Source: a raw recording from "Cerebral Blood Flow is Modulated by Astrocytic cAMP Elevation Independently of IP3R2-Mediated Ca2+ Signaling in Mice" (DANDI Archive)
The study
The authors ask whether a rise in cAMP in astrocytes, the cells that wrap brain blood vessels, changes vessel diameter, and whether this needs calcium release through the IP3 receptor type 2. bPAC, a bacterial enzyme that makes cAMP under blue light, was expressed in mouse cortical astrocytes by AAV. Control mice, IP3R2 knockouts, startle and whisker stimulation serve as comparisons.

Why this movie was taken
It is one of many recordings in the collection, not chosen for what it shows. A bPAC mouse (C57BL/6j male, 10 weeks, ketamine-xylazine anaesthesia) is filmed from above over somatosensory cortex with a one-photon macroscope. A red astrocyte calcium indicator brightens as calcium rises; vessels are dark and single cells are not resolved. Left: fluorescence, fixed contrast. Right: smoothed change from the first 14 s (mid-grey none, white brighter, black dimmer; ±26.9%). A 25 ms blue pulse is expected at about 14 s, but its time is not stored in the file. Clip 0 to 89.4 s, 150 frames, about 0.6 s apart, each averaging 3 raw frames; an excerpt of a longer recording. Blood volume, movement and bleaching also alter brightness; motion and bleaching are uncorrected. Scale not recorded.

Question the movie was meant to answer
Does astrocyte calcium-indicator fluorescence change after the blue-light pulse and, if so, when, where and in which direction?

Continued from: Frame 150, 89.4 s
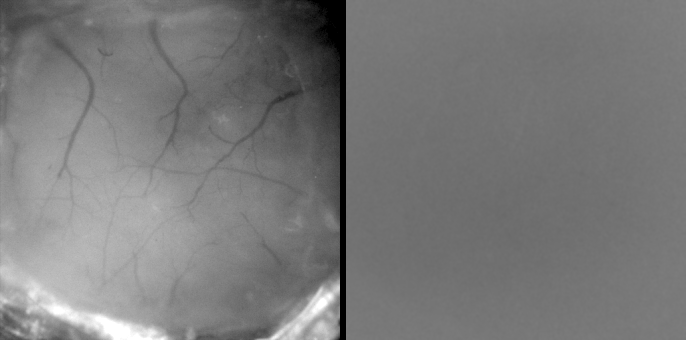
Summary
Astrocytes tile the cortex and wrap its vessels. In this mouse, blue light should make their bPAC produce cAMP, which may trigger calcium release from internal stores. The pooled astrocyte signal stayed nearly flat until about 15.6 s. At 16.2 s indicator fluorescence was up by about 4% over converging fine pial branches and by about 1% around them. The rise grew mostly in place, with flanking cortex climbing more slowly and the map limit of about 27% reached from 18.6 s. The focus peaked around 20-21 s and turned over by 21.6 s, and by 24.6 s the whole responding area was falling. The decline eased as it went, as expected if SERCA and plasma-membrane pumps outpaced fading release, but it did not stop at the starting level. Fluorescence crossed baseline at about 31 s in the distant band and 35 s at the focus, then settled about 4% below it at the focus from 44.4 s, with at most a slight recovery by 89.4 s. No second rise appeared, and the large pial vessels kept their width within a few percent.

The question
Largely answered. Astrocyte indicator fluorescence increases after the expected pulse, then falls. Frames at 15.6 and 16.2 s bracket the onset, about 2 s after the expected pulse; 16.8-21.0 s show the rise and peak, and 23.4-32.4 s the decline. The increase is broad, strongest over the lower converging pial branches, with a shallow second crest in a distant band. A smaller decrease follows, from about 31-35 s onward. Two control mice filmed in the same way show no rise, only a slow loss of 2-3%, and the other bPAC recordings examined, including a second from this mouse with the same focus, show a similar rise and undershoot. A bPAC-dependent calcium release is therefore the best explanation of the rise. Exact latency and true peak are unavailable because pulse time is not stored and the map saturates, and nothing here tests IP3R2.

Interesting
1. All regions began to rise within about a frame, but the flanks climbed more slowly, and a distant band peaked only slightly above the cortex between it and the focus (about 14% against 12%). This suggests parallel release scaled by the local bPAC or light dose rather than a travelling wave. Confidence is moderate, since scatter and uneven expression blur the pattern. Map bPAC expression and light, vary pulse energy, and block ATP receptors or gap junctions.

2. The calcium rise was a single transient, already falling about 7 s after the expected pulse, although cAMP probably outlasted the peak; in neurons a bPAC-evoked cAMP-gated current takes about 10 s to halve [PMC8522238]. Release may inactivate or stores may partly drain. The single transient is clear, but its mechanism is a guess. Image cAMP and store calcium together, and test paired pulses at different intervals.

3. Dimming appeared first in the distant band and beyond the oblique vessel, then at the former focus, and by about 50 s it matched the map of the earlier rise closely. The large vessels dimmed less than the tissue, just as they had brightened less, which fits lumens without indicator. Lower resting calcium or lost indicator fits this map well; small-vessel blood volume that follows the response could too, and bleaching adds a share, as in controls. Confidence in the dimming is high, but low in any one cause. Add intrinsic haemoglobin imaging, two-photon capillary diameters and a calcium-insensitive fluorophore.

